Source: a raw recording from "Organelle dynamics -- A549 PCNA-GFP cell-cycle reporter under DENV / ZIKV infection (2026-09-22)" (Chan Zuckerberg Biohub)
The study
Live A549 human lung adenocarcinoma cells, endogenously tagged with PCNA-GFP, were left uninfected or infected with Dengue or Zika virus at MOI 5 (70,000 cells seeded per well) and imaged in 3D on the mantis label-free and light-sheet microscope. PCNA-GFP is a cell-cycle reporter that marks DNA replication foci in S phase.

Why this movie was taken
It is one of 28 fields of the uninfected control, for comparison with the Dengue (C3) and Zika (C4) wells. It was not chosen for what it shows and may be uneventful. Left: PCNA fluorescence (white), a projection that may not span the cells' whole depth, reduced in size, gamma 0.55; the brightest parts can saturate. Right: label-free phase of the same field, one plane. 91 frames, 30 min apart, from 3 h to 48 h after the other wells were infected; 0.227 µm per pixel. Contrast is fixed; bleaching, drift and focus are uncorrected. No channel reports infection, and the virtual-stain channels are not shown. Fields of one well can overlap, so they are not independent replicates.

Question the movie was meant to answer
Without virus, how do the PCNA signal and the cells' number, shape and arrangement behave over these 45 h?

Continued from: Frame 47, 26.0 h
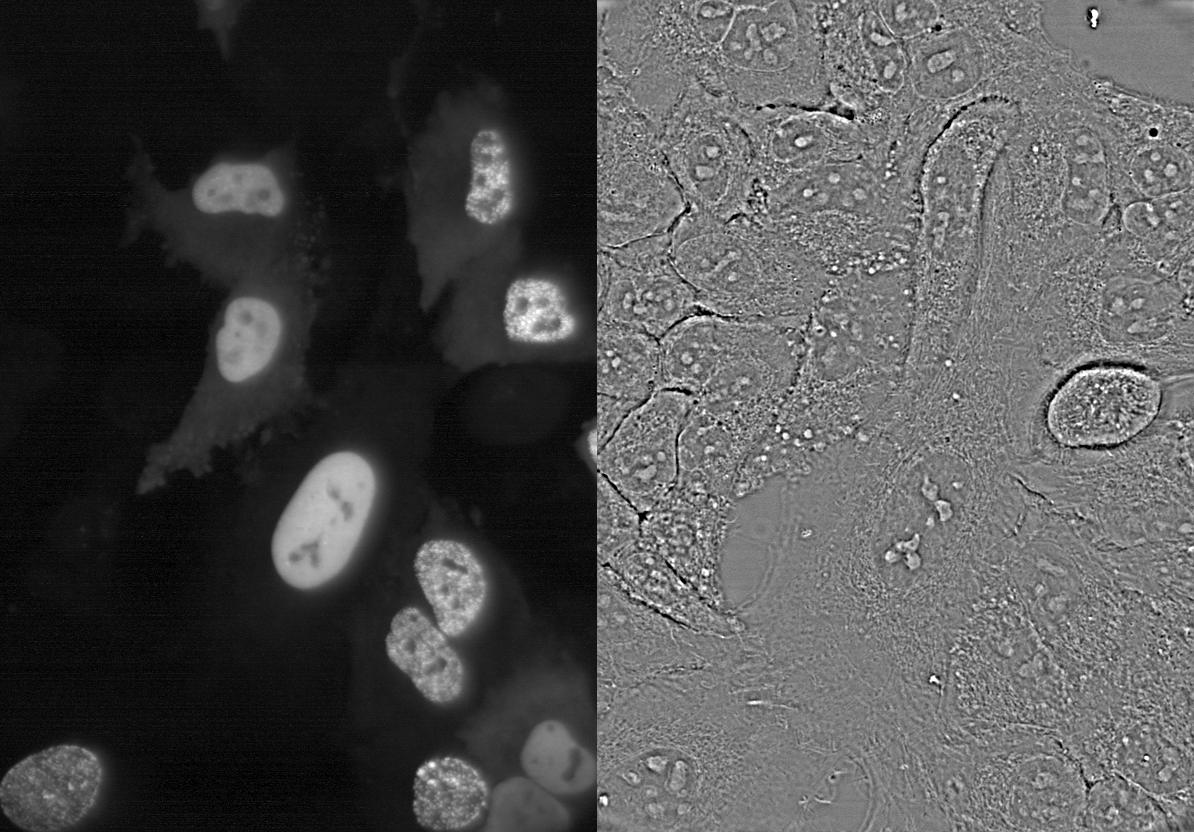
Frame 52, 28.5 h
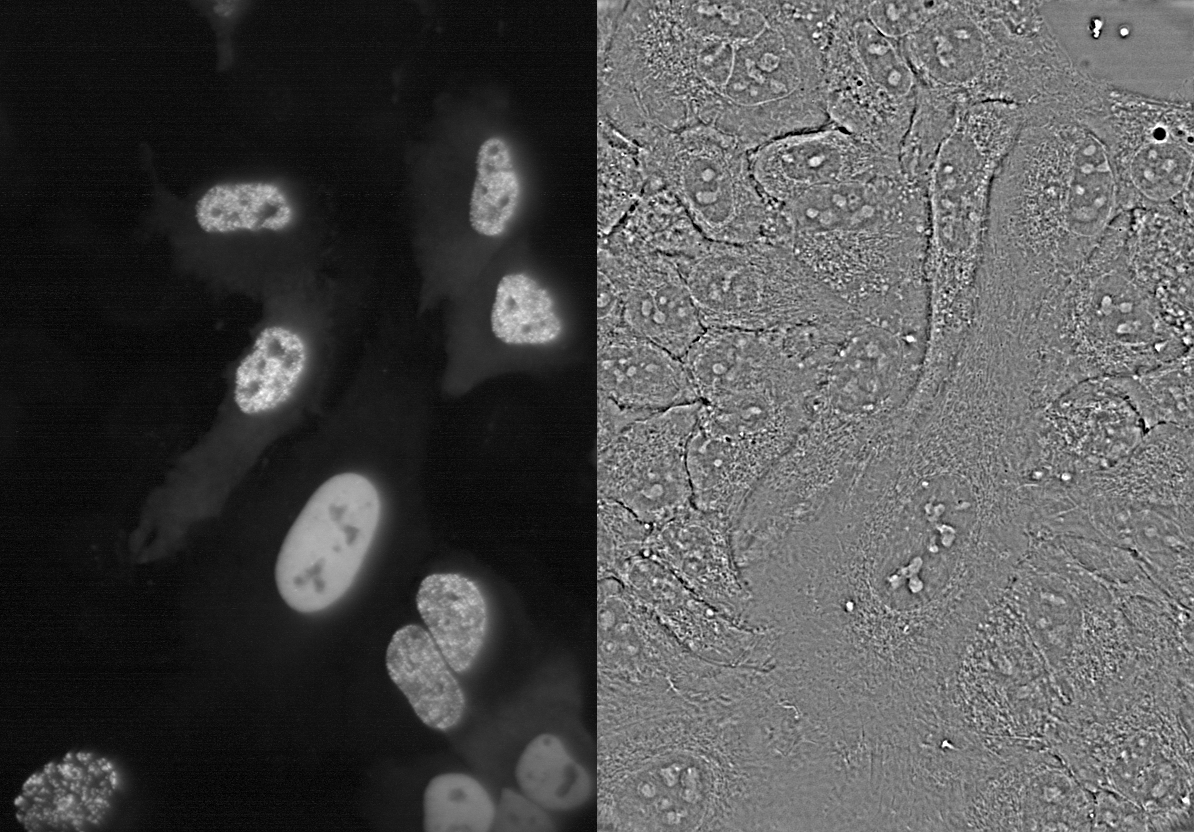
The upper-left cell's daughters enter S phase within about 30 min of each other. PCNA gathers into foci in the upper nucleus by 26.5 h and the lower by 27 h, giving G1 phases of about 8 and 8.5 h after cleavage. As in the notched cell's daughters, the first foci are clumpy and then multiply. The vesicle-rich cell's daughters now also show finer, more even grain, so this may be the usual early-S sequence here.

The lower-edge nucleus finishes replication: large foci at 27 h are almost gone by 27.5 h as clamps unload. Counting from its first foci at 12.5 h, S lasted about 15 h. The lower-left nucleus now has coarse foci in a darker nucleoplasm, consistent with mid-to-late S. The large nucleus stays smooth, now 13.5 h.

The rounded PCNA-poor cell at right has divided by 27 h, passing through a blebbing pair; another rounds nearby and flattens by 28.5 h, probably after dividing. Spreading lamellae, including the lower upper-left daughter's, cover most of the remaining central gap.

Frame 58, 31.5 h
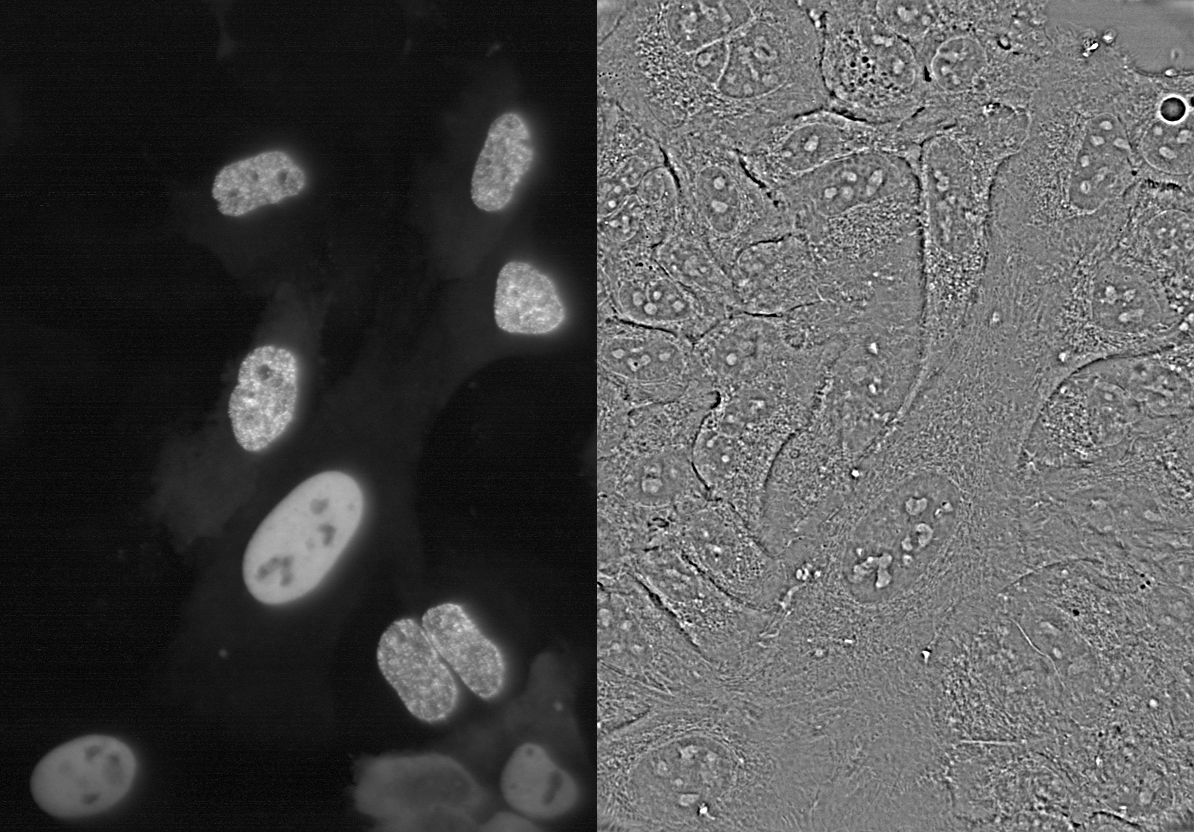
The lower-left nucleus finishes replication: its coarse foci thin out at 29 h and give way to a smooth PCNA pool by 29.5 h. Counting from its granular appearance by 16.5 h, S phase lasted about 13 h, somewhat shorter than the lower-edge cell's 15 h.

The lower-edge cell goes on into mitosis, rounding by 29.5 h with its PCNA dispersed, about 2 h after its foci disappeared. At 30 h a smaller PCNA-filled body holds a dark, crescent-shaped band of chromatin, with another body beneath it, so it has probably just cleaved at the field edge. By 31.5 h a boundary separates two flat cells there. Their new nuclei hold less PCNA than the cytoplasm around them, so import is far slower here than in the upper-left and vesicle-rich daughters.

In all four daughters of those two cells, foci become finer and nucleolar gaps less distinct, consistent with spreading early-S replication. The notched cell's daughter nuclei remain fine-grained over 10 h into S, turning about each other in close contact. The large nucleus stays smooth at 16.5 h, strengthening the arrest reading.

Two PCNA-poor cells, at the top and left, round at 29 h, bleb, then flatten by 30 h, probably after dividing.

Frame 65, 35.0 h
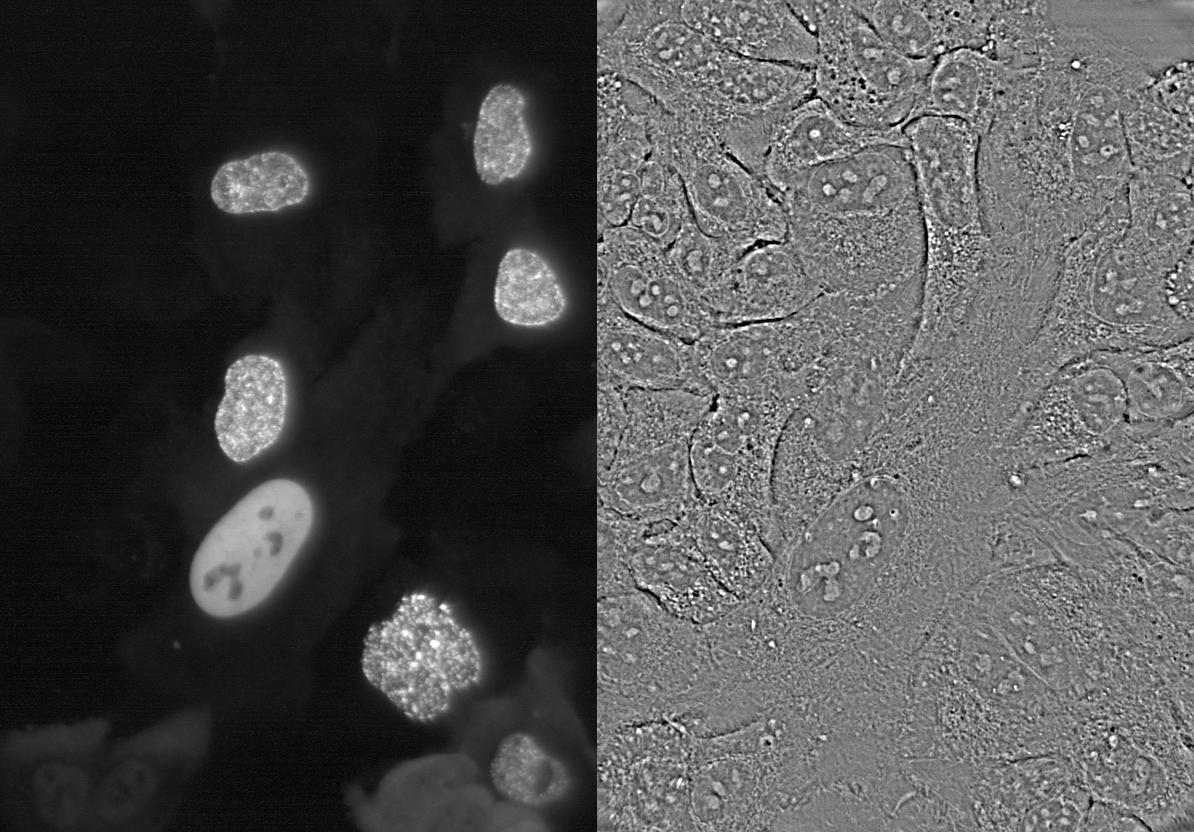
The lower-left cell divides, closing another fully followed S phase, G2 and mitosis. Its PCNA pool stays nuclear and smooth to 32 h, fills the cytoplasm by 32.5 h as the envelope breaks down, and shows a darker band, probably the metaphase plate, in the rounded cell at 33 h. It has cleaved into two by 33.5 h, and faint nuclei are visible in the flat daughters by 34 h. G2 lasted about 3 h, matching most of the other dividing cells.

The lower-right nucleus finally enters S phase, its smooth PCNA turning granular by 35 h. It has been smooth since 3 h, so it waited at least 31.5 h in an apparent G1 or a resting state, far longer than any other followed cell, yet it was not permanently arrested.

The notched cell's daughter nuclei, 14 h into S, shift together from fine grain to large bright foci by 34.5–35 h, fitting late replication. They increasingly overlap, which in a projection can mean stacking rather than fusion. Rim foci sharpen in the lower upper-left daughter, suggesting mid S.

The large nucleus stays smooth at 20 h, still apparently G2-arrested. PCNA-poor cells at the top and upper right round by 34 h and flatten by 35 h, probably dividing.

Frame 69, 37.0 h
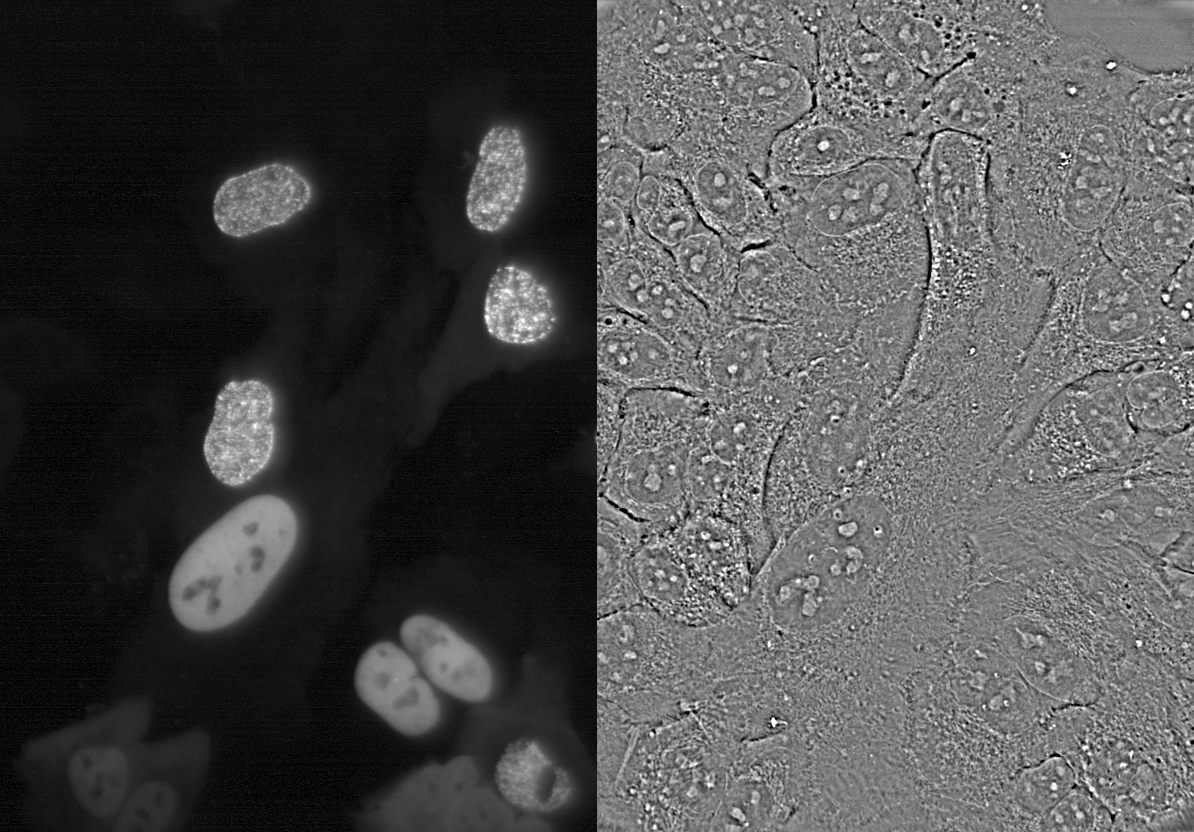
The notched cell's two daughter nuclei finish replication about 30 min apart. Their coarse foci are at their brightest at 35.5 h. By 36 h the upper daughter's nucleus has mostly refilled with smooth PCNA, while the lower keeps a few bright foci in a dark nucleoplasm until it too is smooth by 36.5 h. The upper entered S second yet leaves first, so S lasted about 15 h in it and 16 h in its sister. Two separate smooth outlines now rule out nuclear fusion. Phase still shows no boundary between the cells, but the offsets at both ends of S suit two sister cells timing replication independently.

The vesicle-rich cell's daughters, 12–13 h into S, advance to coarser foci, most clearly in the lower one, whose nucleoplasm darkens as in earlier late-S nuclei. The upper-left daughters keep fine, partly rim-lining foci. The lower-right nucleus stays granular, supporting S-phase entry.

The lower-left cell's daughters concentrate smooth PCNA in their nuclei, consistent with G1 import. The large nucleus remains smooth, now at 22 h. Its PCNA signal, steady since S phase ended, drops by about a fifth between 36 and 37 h, which could be real loss or a coverage effect.

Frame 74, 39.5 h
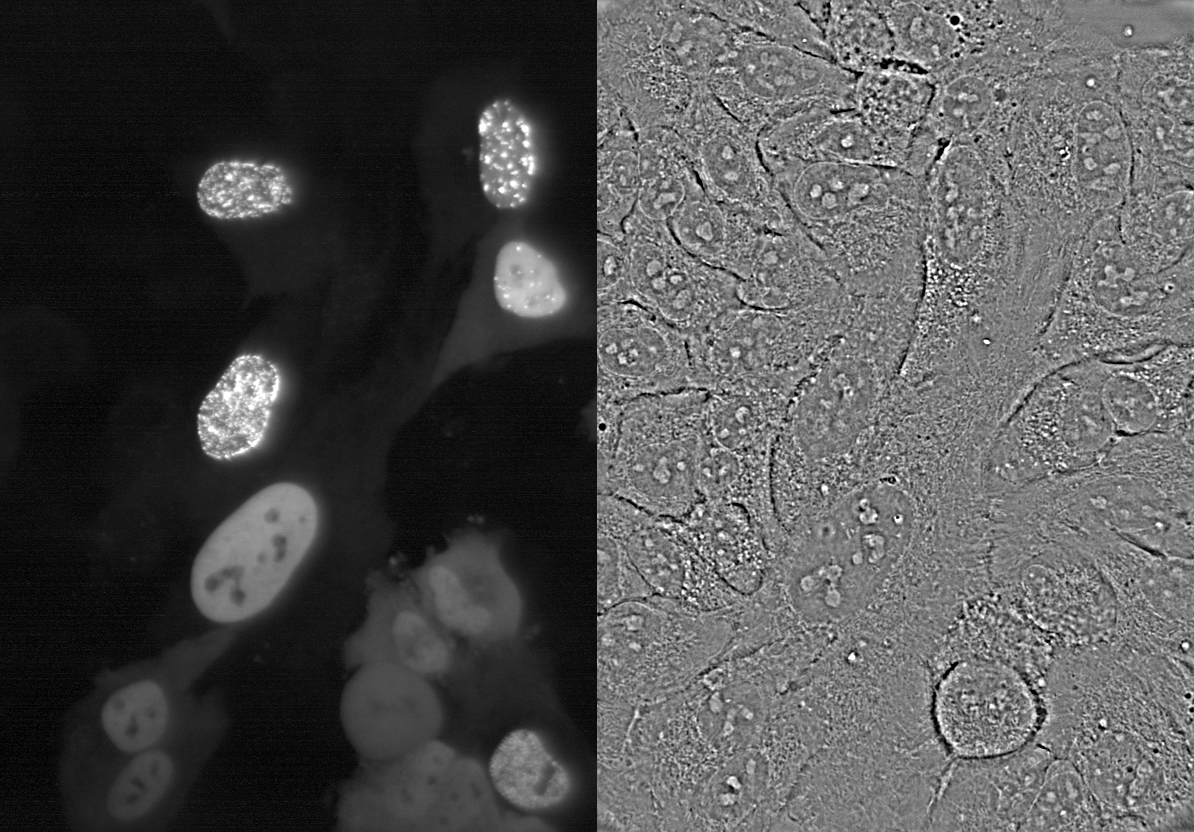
The notched cell's two daughters enter mitosis about 1 h apart, each on its own, as two separate cells. One rounds alone at 38.5 h with PCNA dispersed and a faint dark band, probably the metaphase plate, while its sister keeps an intact, PCNA-filled nucleus. The first has become two blebbing daughters by 39 h, and their nuclei regain PCNA by 39.5 h, when the sister rounds in turn. G2 lasted about 2–3.5 h, longer than their mother's, and the first daughter has now completed a full cycle of roughly 29.5 h between cleavages.

The lower vesicle-rich daughter finishes bulk replication: large, bright foci at 39 h collapse within 30 min to a smooth pool with a few dots, after about 15.5 h in S. Its sister now has large, separate late-S foci, and both upper-left daughters coarsen toward late S. The large nucleus stays smooth at 24.5 h, and its PCNA signal keeps falling slowly. A PCNA-poor cell at the top rounds by 39 h, probably to divide.

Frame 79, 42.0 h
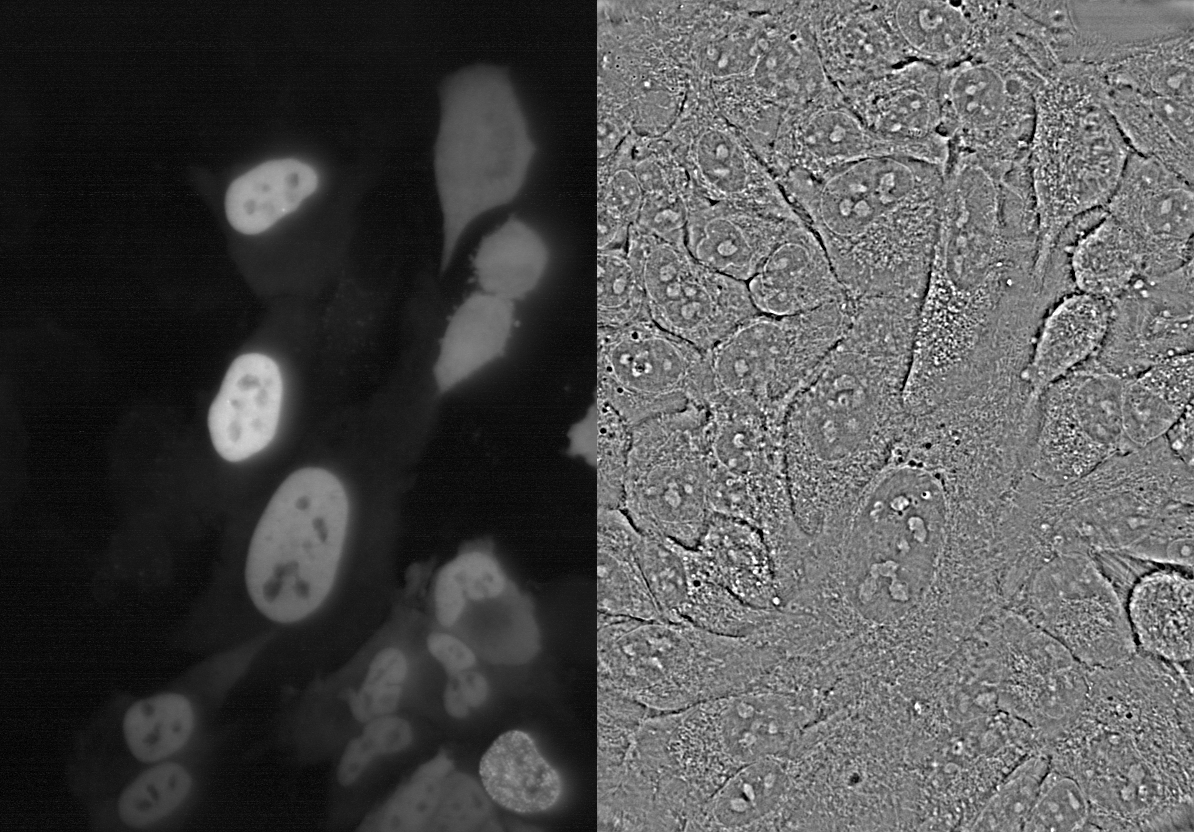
Both vesicle-rich daughters pass through G2 in about 2 h, the upper-left daughters finish replication, and the uninfected cells keep cycling despite crowding. The lower vesicle-rich daughter stays smooth to 41 h, rounds by 41.5 h with dispersed PCNA and a dark plate-like band, and becomes two blebbing daughters by 42 h, about 24 h after its own birth. Its sister loses its foci by 40 h, after about 15 h in S. By 42 h its PCNA fills the whole cell, consistent with envelope breakdown, although it is not yet fully round.

The upper-left daughters lose their foci by 41 and 41.5 h, keeping the 30 min offset with which they entered S. Each spent about 14.5 h there, so S length looks closely matched between these sisters.

The second notched daughter cleaves by 40 h, about 30.5 h after its own birth, and all four granddaughters have flattened, with PCNA returning to their nuclei. The large nucleus stays smooth at 27 h, but has lost nearly 40% of its PCNA signal since 36 h while still enlarging. Loss of PCNA marks cell-cycle exit in several cell types, though not in HeLa [PMC5464964], so its arrest may be deepening. A PCNA-poor cell rounds at the right edge, probably to divide.

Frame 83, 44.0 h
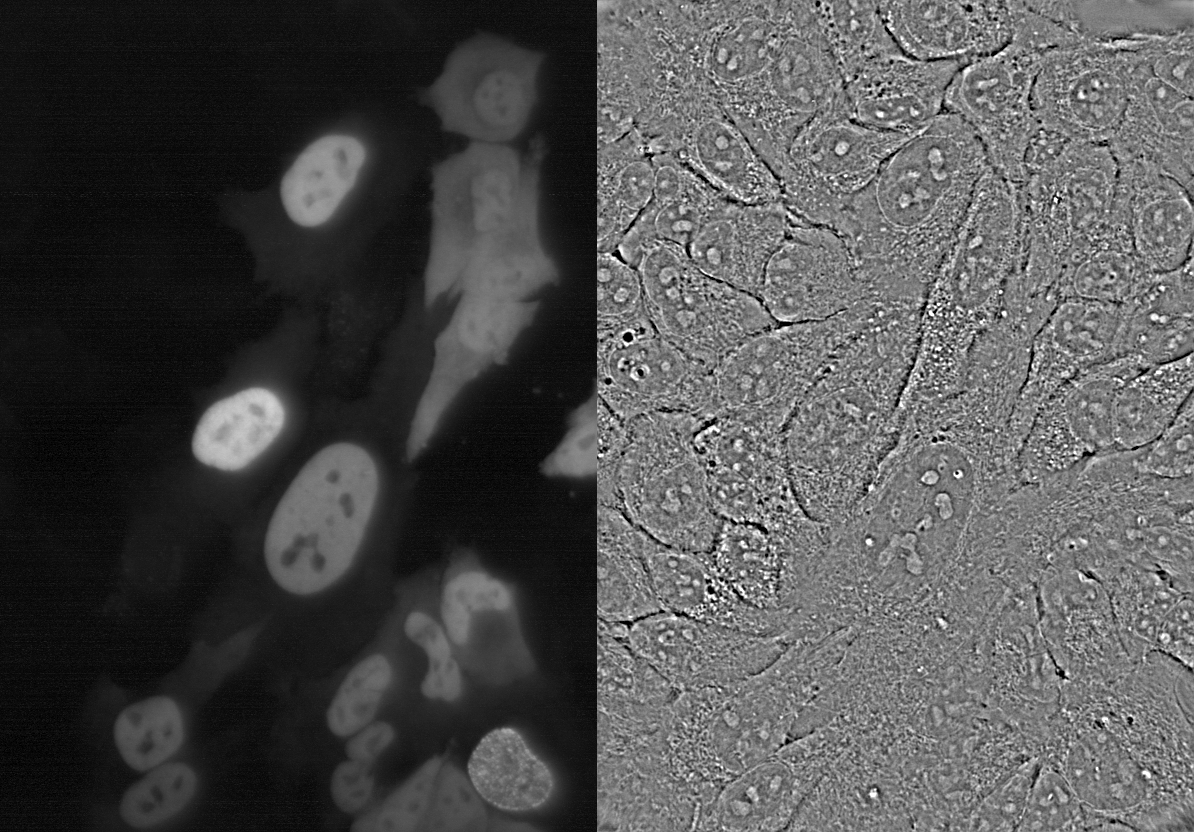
The upper vesicle-rich daughter completes mitosis, so this family now has four granddaughters. The cell whose PCNA filled its body at 42 h has cleaved into two by 42.5 h, about 24.5 h after its own birth and half an hour behind its sister. All four flatten as their blebs subside, fitting renewed adhesion and a relaxing cortex. Their nuclei become visible with nucleolar gaps, but at 44 h much PCNA is still cytoplasmic, so nuclear accumulation is gradual.

The upper-left daughters remain in apparent G2, 2.5–3 h after losing their foci, a normal length here. The lower-right nucleus, 9 h after turning granular, gains sharper interior and rim foci, suggesting mid-S. The notched cell's granddaughters and lower-left pair stay smooth, the latter after about 10 h in G1; some granddaughter nuclei are lobed, as their mothers' were. The large nucleus is smooth at 29 h.

PCNA-poor cells at the right and left margins round, then flatten by 43–43.5 h, probably dividing.

